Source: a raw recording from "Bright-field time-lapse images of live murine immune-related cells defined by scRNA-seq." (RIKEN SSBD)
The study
Single live mouse cells were filmed in bright field, then isolated with an automated cell picker and profiled by single-cell RNA sequencing, which gave each cell its type. One set covers three cell lines (T cell, leukemia, hematopoietic progenitor), apparently imaged as a mixture (inferred from the file name); another covers primary blood mononuclear cells.

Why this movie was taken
It is one of many recordings collected to pair label-free images of a living cell with its sequencing-defined type. This cell was assigned to the T cell line. No treatment, stimulus or control is recorded; medium, temperature and substrate are unknown. Greyscale transmitted light, Nikon Ti2-E inverted microscope, 20x objective, one focal plane; brightness is optical contrast that depends on focus, not a reporter. 30 frames, 1 min apart, 0 to 29 min. The field is a 32 x 32 µm crop, enlarged 4x from 100 x 100 pixels (0.08 µm per pixel as shown), with fixed contrast and no frames dropped or averaged. The crop appears re-centred on the cell in each frame (inferred), so travel across the dish cannot be read.

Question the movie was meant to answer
What do the outline, size and internal texture of a single live T-line cell look like over half an hour, and do they change?

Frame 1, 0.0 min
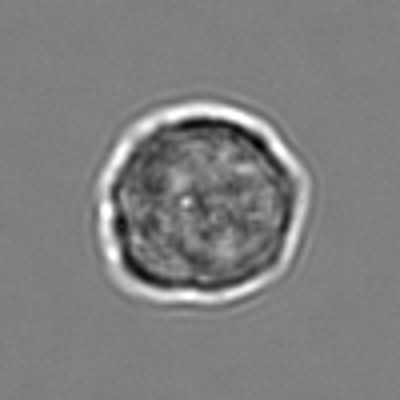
This is a single cell from a mouse T cell line, a lymphocyte that normally grows in suspension. In such cells a large nucleus fills most of the volume, and a thin shell of cytoplasm holds mitochondria, vesicles and lipid droplets. Beneath the membrane, an actin-myosin cortex holds the cell round. Where it weakens or detaches, internal pressure can push out a bleb, whereas local actin polymerisation can drive a protrusion. The unstained recording asks how much outline, size and internal texture change over half an hour, before sequencing gives the cell its identity.

At the start the cell is intact and mostly rounded, about 14-15 µm across. That is roughly twice a resting mouse T cell, as expected of a growing, cycling line. Its continuous, strongly refracting edge suggests an intact membrane and dense contents, although focus also shapes that contrast. The cortex is not evenly shaped: one flank forms a blunt corner and the opposite side is gently scalloped, probably reflecting local differences in tension or actin activity. The mottled interior probably combines chromatin and overlying organelles, with no nuclear boundary I can trace. One compact, refractile granule near the centre could be a lipid droplet or vesicle. No cleavage furrow, large bleb or fragmentation suggests division or death, but one frame cannot show whether the shape is changing.

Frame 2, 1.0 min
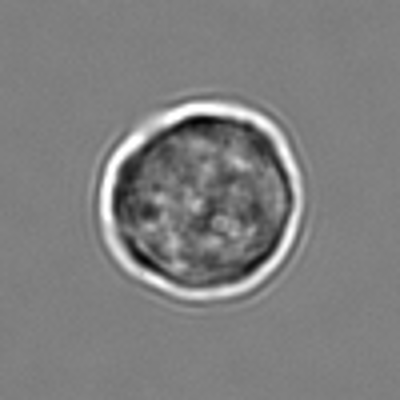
The cell's surface is not fixed: within one minute the blunt corner has been lost and the scalloped flank opposite has smoothed, while a shallow flattening has appeared along the upper flank next to a broad rounded shoulder. The outline has also shrunk by about 6% in area, mostly in width, as expected if drawing in the corner returned its contents to a rounder body, although a thicker cell out of plane or a focus change could do the same; this is too little to show volume loss. Lymphocyte cortical actin typically turns over within tens of seconds, so local relaxation at the old corner and contraction elsewhere could probably do this. A loosely attached cell could also roll, carrying the corner out of profile, and one interval cannot separate the two.

The interior has changed as well. The compact central granule is no longer distinct, leaving only a diffuse patch nearby, and a small cluster of ring-like bodies, possibly vesicles, is clearer beside the centre. Organelle movement, rolling or a slight focus change could each explain this, so I would not call the granule lost. The edge remains continuous, with no sign of bleb detachment or division.

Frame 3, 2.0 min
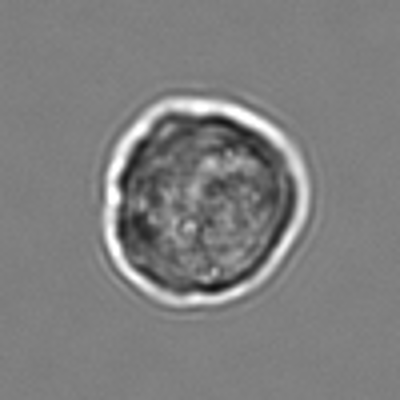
The cell keeps remodelling its surface. The upper flank that was flattened a minute ago now bulges outward by roughly 1 µm into a blunt shoulder, while the neighbouring side becomes finely scalloped and the opposite side forms a broad corner. Pale, granule-poor material lies beneath the new shoulder, bounded inwardly by a darker arc. This suggests cytoplasm pushed into a locally weakened cortex as a shallow bleb, although actin polymerisation could produce a similar low protrusion. Blebs in other cells typically inflate within tens of seconds (10-30 s, PMC4632591), so one-minute sampling misses the step that would distinguish them.

The interior looks finer-grained, the ring-like bodies are no longer recognisable, and compact granules lie off-centre and near the lower edge. Rolling or refocusing could bring different organelles into view, so I cannot match granules between frames. A curved line inside the broad corner might be the nuclear edge or a membrane fold. The outline is about 6% larger in area, undoing the previous minute's shrinkage, as a bulging cell would show without gaining volume; the edge remains continuous.

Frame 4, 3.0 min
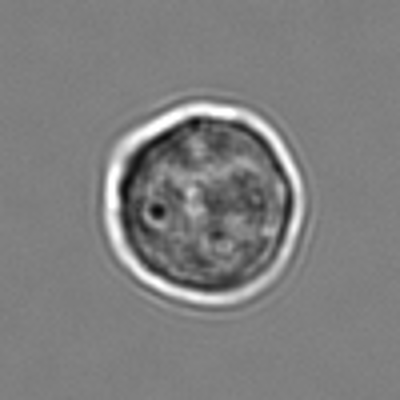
The shoulder bulge has gone within a minute, leaving that flank nearly straight, and the scalloped side beside it has smoothed, so the cell is rounder and its outline about 6% smaller in area. Reabsorption would fit a shallow bleb: in other cells, a cortex reforms under the bare membrane and is drawn back in over roughly 1-2 min, probably by myosin (PMC4632591), and T cells short of Arp3 retract blebs in about half a minute (PMC7028084). The straight flank could reflect renewed cortical tension, but an actin protrusion could also have retracted, or the cell rolled.

Inside, a round, dark body about 1 µm across, with a pale surround, is now sharply visible near the formerly scalloped side. A diffuse dark patch lay close by a minute ago, so the body may have come into better focus rather than formed. It is probably a lipid droplet or vesicle; small refractile spheres can look dark or bright depending on focal height. The coarser texture elsewhere also suggests a different optical plane, so I read no chromatin change into it.

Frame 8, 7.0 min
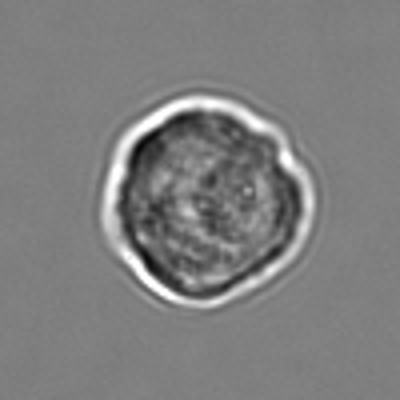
The cell has gone from nearly smooth to distinctly angular, so its cortex is probably being pulled and released unevenly. At 4 min it was a smooth, slightly flattened oval. Small ripples appeared along the upper flank at 5 min, and by 7 min a sharp notch separates that flank from a rounded bulge on the side away from the dark granule, while both lower flanks have straightened. A notch between two bulges could mark a band of actin-myosin contraction or a still-attached patch of cortex beside a bleb or protrusion. Most of this change came in the last minute, when the outline grew by about a tenth in both width and height. This is the largest one-minute change in projected area so far; slight spreading, protrusion or a focus shift could explain it better than true growth.

The dark granule faded but left a weak trace near the same flank through 6 min, and perhaps 7 min, which argues against a large roll and favours real reshaping. If it is the same body, it moved about 2 µm along the rim between 4 and 5 min, and the texture shifted in the same sense, so a turn of about 20° may have contributed then. A curved band around part of the interior at 5 and 6 min, possibly a nuclear edge or fold, has since become indistinct.

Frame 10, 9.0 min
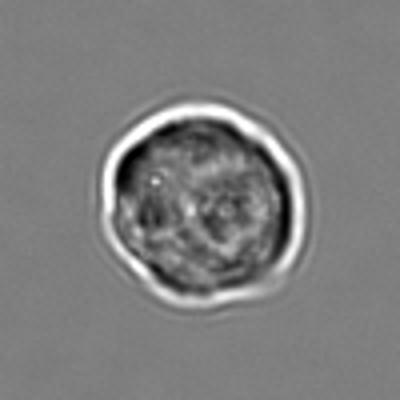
The cell's surface deformations are turning over rather than building into a lasting constriction. The notch of 7 min had opened out by 8 min, so a short-lived cortical contraction or fold explains it better than a division furrow. The cell was then diamond-shaped, with pale cytoplasm filling the corner near the dark patch, inside which ran a dark arc, possibly the nuclear edge or an old cortical boundary. By 9 min both side corners had blunted and the cell was about 8% narrower than at 8 min. That leaves it still slightly wider than at 6 min, so the broadening has only partly reversed; a spreading that is relaxing fits this better than growth.

A new low-contrast lip, about 2-3 µm long, has appeared at the lower flank away from the dark patch. It is probably a thin actin-driven ruffle or small bleb, partly out of focus.

The dark patch remains near the same flank, weakly arguing against a large roll. Bright granules differ between frames and cannot be matched, so they do not show directed transport.

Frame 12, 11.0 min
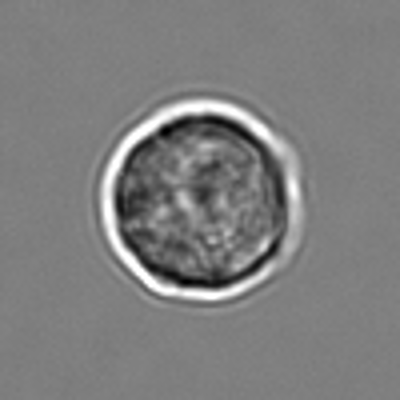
The cell has withdrawn one protrusion and put out a broader one on the same general side, away from the dark patch. By 10 min the small lip had gone, leaving a smooth oval with a blunt corner. By 11 min a thin, low-contrast crescent, roughly 8-10 µm along the edge but only about 1 µm deep, lines that side while the rest of the cell is nearly round. The dark border of the cell body continues beneath it, so this could be a shallow bleb over the old cortex or an actin-rich ruffle lying partly out of focus. Two protrusions here within two minutes hint at a locally weak or actin-active cortex, but they do not establish lasting polarity.

Inside, concentric arcs around a small central body at 10 min could be the nucleus and a nucleolus, or diffraction around a granule. They are indistinct by 11 min, so focus probably contributes. Overall size is unchanged.

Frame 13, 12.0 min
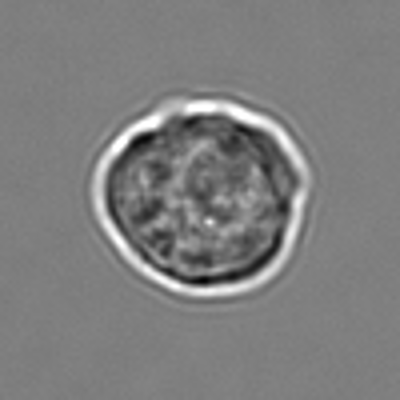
The cell has reshaped the thin crescent of 11 min into a more definite bulge, on the same side away from the dark patch. Its upper part now forms a blunt corner ending at a sharp notch, while the flank below has regained a smooth, continuous edge. Pale, granule-poor cytoplasm fills the bulge, about 1-2 µm deep, and a dark oblique line separates it from the mottled interior. That line is probably the old cortex left behind as the membrane lifted, so a bleb now seems likelier than a ruffle, though a membrane fold or the nuclear edge could look similar.

The opposite flank has been drawn out as well, so the cell is about a tenth wider while only 2% shorter, and its outline is about 5% larger in area. Redistribution of contents can change the proportions, but the extra area also needs some flattening out of plane, lifted membrane or a focus shift. A second faint lip, about 2 µm long, has appeared on the upper flank, so cortical weakness or actin activity is not confined to one side. One compact granule below the centre is brighter, but focus could account for that.

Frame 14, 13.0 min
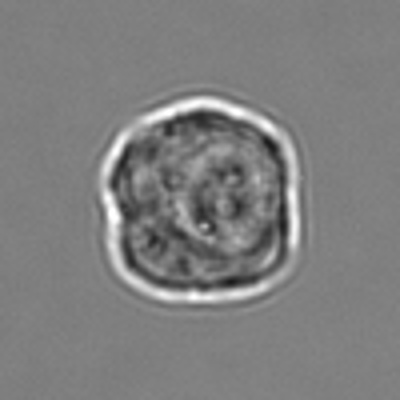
The cell has withdrawn the bulge of 12 min: its notch, pale cytoplasm and inner oblique line are gone, leaving a nearly straight flank. Recovery within a minute fits a bleb whose membrane regained a contractile cortex, though a retracting ruffle remains possible. The faint upper lip has gone too. Meanwhile a notch has formed on the opposite flank, beside the former dark patch, below a low bulge, and the lower corners have filled out. The cell is about 8% narrower but 5% taller and boxier, so its outline is another 5% larger in area. Contents have moved into the corners, and the cell may also have flattened or shifted in focus, since its edge contrast is weak here. Cortical activity is not confined to one side.

A compact bright granule lies within about 1 µm of its previous position and is probably the same one, arguing against a large roll. Around it, a curved boundary, partly visible a minute ago, now outlines an off-centre domain roughly 8-9 µm across. This is probably the nucleus, with nucleolus-like spots inside and granular cytoplasm beside it, although focus or overlapping organelles could produce the same pattern.

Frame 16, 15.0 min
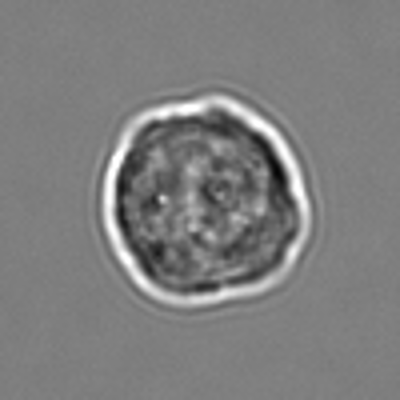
The cell keeps shifting its active cortex from place to place. By 14 min the notch beside the former dark patch had become a low corner, and a blunt lobe about 1 µm high rose beside a sharp step on the upper flank. By 15 min that lobe is lower and its step softer, while the flank away from the former dark patch carries a shallow bulge. This is the side that bulged at 11-12 min, and again pale cytoplasm lies outside a dark inner line, as expected if membrane has lifted off old cortex. Repeated bulging here fits a locally weak cortex, but a ruffle or fold could look similar.

The curved boundary persisted at 14 min between granular cytoplasm and the off-centre domain, which strengthens the nuclear reading, but by 15 min it is much less distinct. A ring-like body in that cytoplasm, probably the same throughout, becomes a bright spot after shifting only 1-2 µm. A dark granule near the lower flank also stays nearby. Focus change and modest organelle movement therefore explain the interior better than a large roll.

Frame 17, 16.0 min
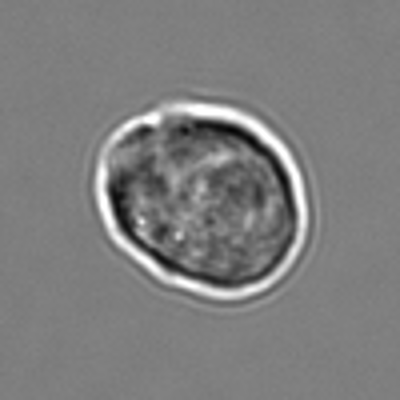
The cell has drawn in its recent bulge and pushed cytoplasm toward the opposite, upper shoulder, turning a nearly round outline into an oval. The long axis has barely grown while the short axis is about a tenth shorter, so cortical contraction across the cell probably squeezed its contents lengthwise. The slightly smaller outline need not mean volume loss, because the cell may have thickened out of plane.

The new rounded shoulder, on the former dark patch's side, ends at a notch about 4 µm from the step of 15 min. Pale cytoplasm under its thinner edge, with darker material inward, again suggests a shallow bleb, though a ruffle remains possible. The notch could be that step carried around by partial rotation, but the lower contour does not follow it, so reshaping must contribute.

Two bright granules now lie near the lower flank on this side; neither is securely matched to the earlier spot. A pale arc beside the off-centre domain may be the nuclear edge returning to focus.

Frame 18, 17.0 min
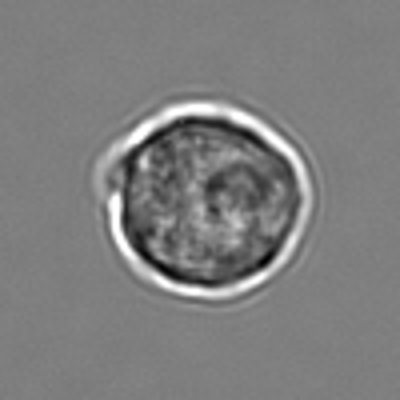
The cell has drawn in most of the shoulder and relaxed from an oval to a nearly round body. The lengthwise squeeze of 16 min was therefore brief and reversible, as expected if cortical tension evened out again. The notch beside the shoulder has gone, but a small, low-contrast blister, roughly 3-4 µm long and 1 µm deep, remains or has newly formed at the shoulder's far end. The dark border of the cell body runs unbroken behind it, like the crescent of 11 min, so it is probably membrane lifted off the cortex; an out-of-focus ruffle remains possible. The opposite flank has become a blunt corner.

Inside, a dark spot near the centre has shifted only about 1 µm, weakly arguing against a large roll. Beside it, a dark horseshoe about 5 µm across now stands out in the presumed nucleus. It could be dense chromatin, a nucleolar border or a nuclear fold, but focus probably contributes, since the two bright granules have also become indistinct.

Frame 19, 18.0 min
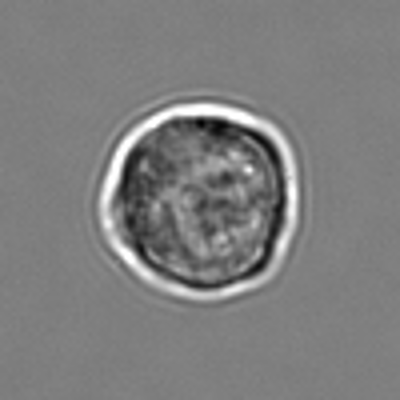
The cell has absorbed its small blister into a smooth, continuous flank within a minute, as expected if a contractile cortex re-formed beneath lifted membrane; a ruffle folding back remains possible. Just below that site, a low corner about 1 µm deep now contains pale material outside a softened dark border. The detached membrane may have spread sideways, or a new shallow bleb may have begun beside the old one. The opposite blunt corner has flattened, with a filled-out shoulder above it and a slight dent below, leaving the cell slightly narrower at almost unchanged height.

A granule near the blister's flank, fainter but within about 0.5 µm of its previous position, argues against a large roll. The dark horseshoe has given way to separate spots, so focus or overlapping organelles now explain it better than a stable chromatin structure. A faint curved boundary again separates granular cytoplasm from the off-centre domain, modestly supporting the nuclear reading. Bright granules on the far side have probably come into focus.

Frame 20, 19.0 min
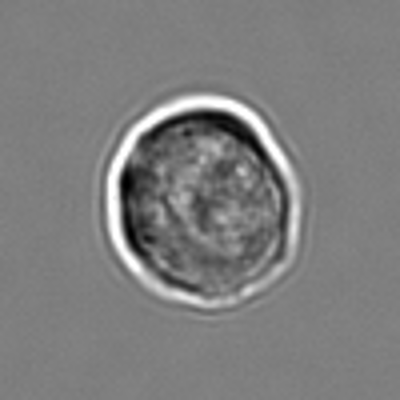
The cell has pulled in the low corner on the blister's flank and become longer, mainly by adding length rather than by narrowing. That flank again has a strong, continuous dark border, as expected if a contractile cortex re-formed beneath a shallow bleb, although focus affects border contrast. The cell is nearly a tenth taller but only about 2% narrower, so its outline gained about 5% in area. A squeeze across the cell can therefore explain little of the lengthening; bulging at the ends, flattening out of plane or a slight turn are likelier.

The active sites have shifted again. Just above the recovered corner, pale material interrupts the dark border, while a low bulge with a weakened border now occupies the cell's lower end. Both could be new shallow blebs or low ruffles.

Inside, a bright granule on the opposite side has dimmed but moved only about 0.6 µm, which argues against a large roll. The curved boundary persists, though it lies about 15-20° more oblique, and the general texture shifted in the same sense, so a modest turn is possible; its persistence further supports a nuclear edge.

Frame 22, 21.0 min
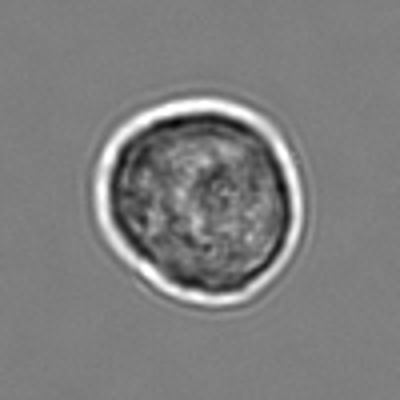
The cell has passed through a brief, uneven contraction and settled into a smoother outline. At 20 min it was scalloped but about equally long in all directions, with a blunt corner and notch on the blister's flank and ripples around the lower end. The lengthwise stretch of 19 min had therefore already reversed. By 21 min that flank had filled out into a broad shoulder and the notch was gone, leaving only a slight dent below, so the cell is now a smooth, mildly oblique oval. It is about 6% wider and 3% shorter than at 19 min. Both pale gaps now have a dark border, consistent with a contractile cortex re-forming under shallow blebs, although focus may contribute.

Inside, a dark spot sharpened at 20 min into a round body about 1 µm across without moving appreciably, so it probably came into focus rather than formed. It then became indistinct. The far-side bright granule probably became the ring in the presumed nucleus at 20 min, then a weaker ring about 1 µm further inward. Diffraction around a granule explains this more simply than a changing nucleolus, though a vesicle remains possible.

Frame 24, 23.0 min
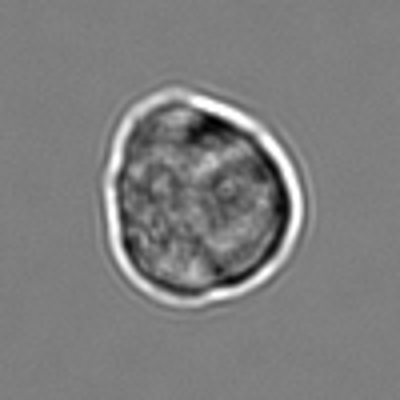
The cell has broken its smooth rounding again, first into an angular shape and then into one broad bulge. By 22 min a notch interrupted the blister's flank, and a low-contrast point about 1 µm high stood on the opposite flank above a straightened edge. A minute later that point was gone and its flank round, while a blunt lobe about 5-6 µm across had risen at the upper end, nearest the blister's flank. The lobe's dark border is weak, its contents are pale, and a dense dark wedge marks its base on one side. This suggests cytoplasm entering a weakened cortex beside a firmer or contracting one, although a broad actin protrusion or membrane fold could look similar.

The cell is only slightly narrower and taller, so its contents were redistributed. The notch has softened to a slight dent, and a small step at the lower end does not amount to a furrow.

A small ring reappears in the presumed nucleus within about 1 µm of its 21 min position; if it is the same body, a large roll is unlikely.

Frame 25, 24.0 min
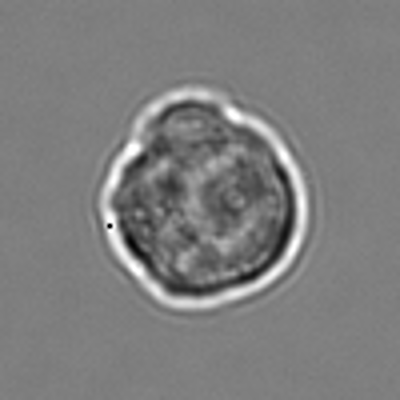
The cell's upper lobe, weakly bounded a minute ago, has become a distinct rounded dome about 8 µm wide at its base and 2-3 µm high, the largest protrusion described so far. Sharp notches now mark both sides, probably where lifted membrane meets firmer or contracting cortex. Its pale, granule-poor contents, with an irregular dark line across the base, favour a bleb over old cortex, though a broad actin protrusion could look similar. A dark rim now lines the tip but is weak on the blister's flank, perhaps because the cortex is re-forming unevenly; focus could also strengthen it.

The dark basal wedge has gone and the lower step has smoothed. Height is unchanged and width only slightly greater, so redistribution remains likelier than growth. The nuclear ring persists after shifting about 1 µm; because the lobe shifted in the same rotational sense, a slight turn may contribute. The presumed nucleus stays in the main body, so the notches do not suggest division.

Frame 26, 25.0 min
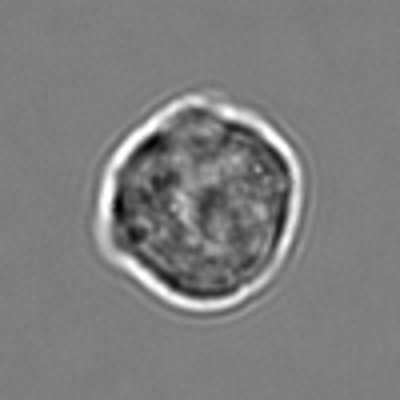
The cell has pulled back most of its large dome within a minute, as expected if a contractile cortex re-formed under a bleb's membrane and pushed the cytoplasm back into the body. Only a blunt peak about 1 µm high remains, and its side notches have nearly filled out. Recovery looks incomplete: the dark border is firm on both sides but still weak across the peak, although focus may contribute. Retraction of an actin protrusion would look similar.

As the dome shrank, a low-contrast lip about 4 µm long and 1 µm deep appeared on the lower part of the blister's flank. Displaced fluid may have found another weak cortical site there, but the order of the two events is not resolved.

A dark patch in the granular cytoplasm has moved less than about 0.5 µm, weakly arguing against a large roll. The nuclear ring is indistinct, and a round dark body has appeared beside the lip; refocusing or local organelle movement could explain both.

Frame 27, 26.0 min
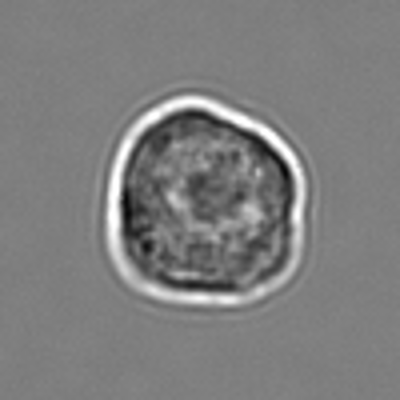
The cell has completed the recovery that looked partial a minute ago. A firm dark border now crosses the former dome's blunt peak, and the lip on the blister's flank has merged into a smooth edge. Both fit a contractile cortex re-forming under lifted membrane, although focus affects border strength and a ruffle could also have retracted.

Activity has shifted to the opposite flank, where a shallow notch now sits above a low bulge reaching toward the lower end. Pale material there lies beyond a weak, oblique dark line, suggesting a new shallow bleb over old cortex. The lower end has flattened. Width and height each fell by about 3%, but the lower corners filled out and the outline's area rose by 2-3%, so the cell has become boxier rather than smaller and redistribution again suffices.

The round dark body beside the former lip is sharper and about 1 µm lower. A bright granule on the far side has moved less than that and not in the matching rotational sense, favouring local movement over a whole-cell roll. A pale ring now partly encloses a darker central region, possibly within the nucleus, though focus could create it.

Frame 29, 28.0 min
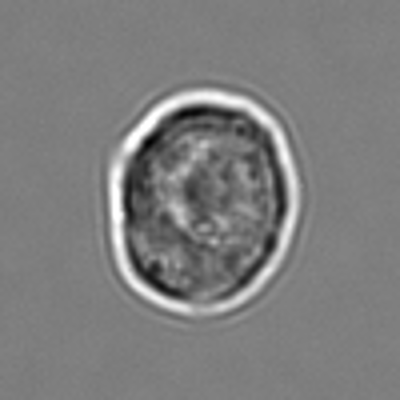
The cell has taken in its newest bulge and then squeezed itself into an oval. At 27 min it was still nearly round but faceted, with straight flanks meeting at blunt corners; the notch opposite the blister's flank had opened out and the low bulge below had shrunk to a slight corner. By 28 min that flank was smooth and firmly dark-bordered, as expected if contractile cortex re-formed beneath a shallow bleb. Over the last minute the cell became about 7% narrower and 6% taller with almost no change in area, so lateral contraction probably pushed contents lengthwise; the oval, about 1.2 times longer than wide, matches the one at 16 min. The weakened border at the lower end may mark a yielding cortex, or focus. A low shoulder remains on the blister's flank.

A far-side granule and, less certainly, the dark body shifted in the same rotational sense by 27 min, allowing a slight turn. A small ring then moved only about 0.5 µm during the elongation, favouring real reshaping. The dark central region and part of its pale surround persist, modestly strengthening the nuclear reading.

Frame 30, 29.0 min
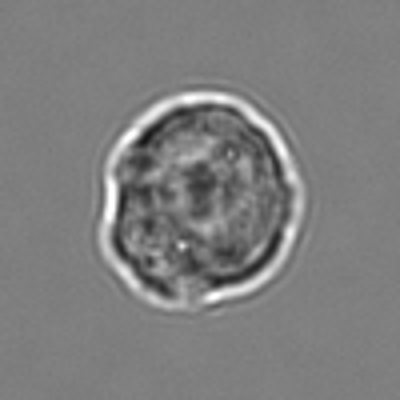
The cell has let its 28 min oval partly relax and resumed uneven bulging. It is about 9% wider and 2% shorter, so the lengthwise squeeze was again temporary, although the cell remains about a tenth longer than wide. The lower-end border, already weak, is now a pale gap about 2 µm wide beside a small step, which favours a yielding cortex there, although focus still contributes. On the blister's flank, a shallow dent separates two low bulges; the upper one has a broken dark border, probably a new bleb beside firmer cortex. The opposite flank has a blunt, weakly bordered corner.

The dark body near the lower end moved only about 0.5 µm, which favours reshaping over a large roll. The dark central region persists, now larger and lobed, perhaps chromatin or nucleoli. A sharp bright granule nearby cannot be securely matched to the earlier ring.

Over the half hour, the cell repeatedly deformed and recovered within minutes, with no division or fragmentation visible. Its outline averaged about 4% more area in the last ten minutes than in the first ten, and ends among its largest values; bulging, slight spreading or growth could each do that. This fits a live cell with an active cortex, but bleb and ruffle remain unresolved without actin or membrane labels.

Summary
This single T-line cell remodels its surface continually while staying compact. Lymphocytes hold their shape with a contractile actin-myosin cortex around pressurised cytoplasm. Where that cortex weakens, membrane can bulge, and rebuilding it pulls the bulge back. The movie fits this cycle, although actin ruffles could explain some events. In mouse T cells short of Arp3, blebs expand in about 19 s and retract in about 32 s (PMC7028084), so one-minute sampling can skip a whole cycle.

The blunt corner at 0 min was gone by 1 min. A shoulder rose at 2 min and vanished by 3 min; a notch at 7 min, when the outline grew by a tenth, opened by 8 min. From 9 to 15 min, several lips and bulges formed on the side away from the early dark patch. The cell became oval at 16 min, then nearly round at 17 min; it lengthened mildly at 19 min, mainly without narrowing, and became oval again at 28 min, relaxing only partly by 29 min. The largest dome peaked at 24 min, mostly retracted by 25 min, and had a firm border by 26 min. Bulging resumed at 29 min. No division or fragmentation was visible.

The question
The movie answers the outline and projected size clearly, and the internal texture only partly. The outline changes almost every minute: nearly round with a corner at 0 min, lipped at 9 min, oval at 16 min, lobed at 23 min, and dented with a pale border gap at 29 min. Projected size stays near 14-15 µm across. Area typically changes by 2-3% between frames and by up to 11% (6 to 7 min), generally larger when the cell bulges and when its edge contrast weakens, so focus contributes. Area also drifts upward by about 4% between the first and last ten minutes; bulging, spreading or growth could cause this, and volume cannot be read from one focal plane. The interior stays mottled, and its granules, rings and dark regions come and go, but focus changes and possible turns prevent most from being followed. An off-centre, probably nuclear domain is clearest at 13-14 min. One untreated cell cannot show what is typical of the line, but two other T-line cells and one progenitor cell from the same set also change outline during their recordings, so the behaviour is not unique to this cell or cell type.

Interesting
1. Larger protrusions shifted from the presumed nuclear side (11-15 min) toward the granular side (mostly from 16 min). This could mean a moving weak cortical region or weak polarity. Confidence is low, because activity also appeared elsewhere, and the interior texture could not be matched reliably from 15 to 16 min, so the cell may have turned. Test with membrane, F-actin and nuclear labels in 3D, filmed every 1-2 seconds; delayed actin recruitment to expanding membrane would support blebbing.

2. The cell became clearly oval twice, at 16 and 28 min, about 1.2 times longer than wide, by narrowing. Whole-cell cortical contractions could do this. The milder lengthening at 19 min added area with little narrowing, so it need not be the same event. I am confident of the two ovals, but not of their cause, and two events establish no rhythm. Test with a myosin reporter, volume imaging and myosin or ROCK inhibition.

3. Granular cytoplasm often lay to one side of the presumed nucleus (13-14, 18-19 and 23 min). It could be organelles gathered near the centrosome. Confidence is moderate for the asymmetry and low for its identity. Test with DNA, centrosome, Golgi and mitochondrial labels.

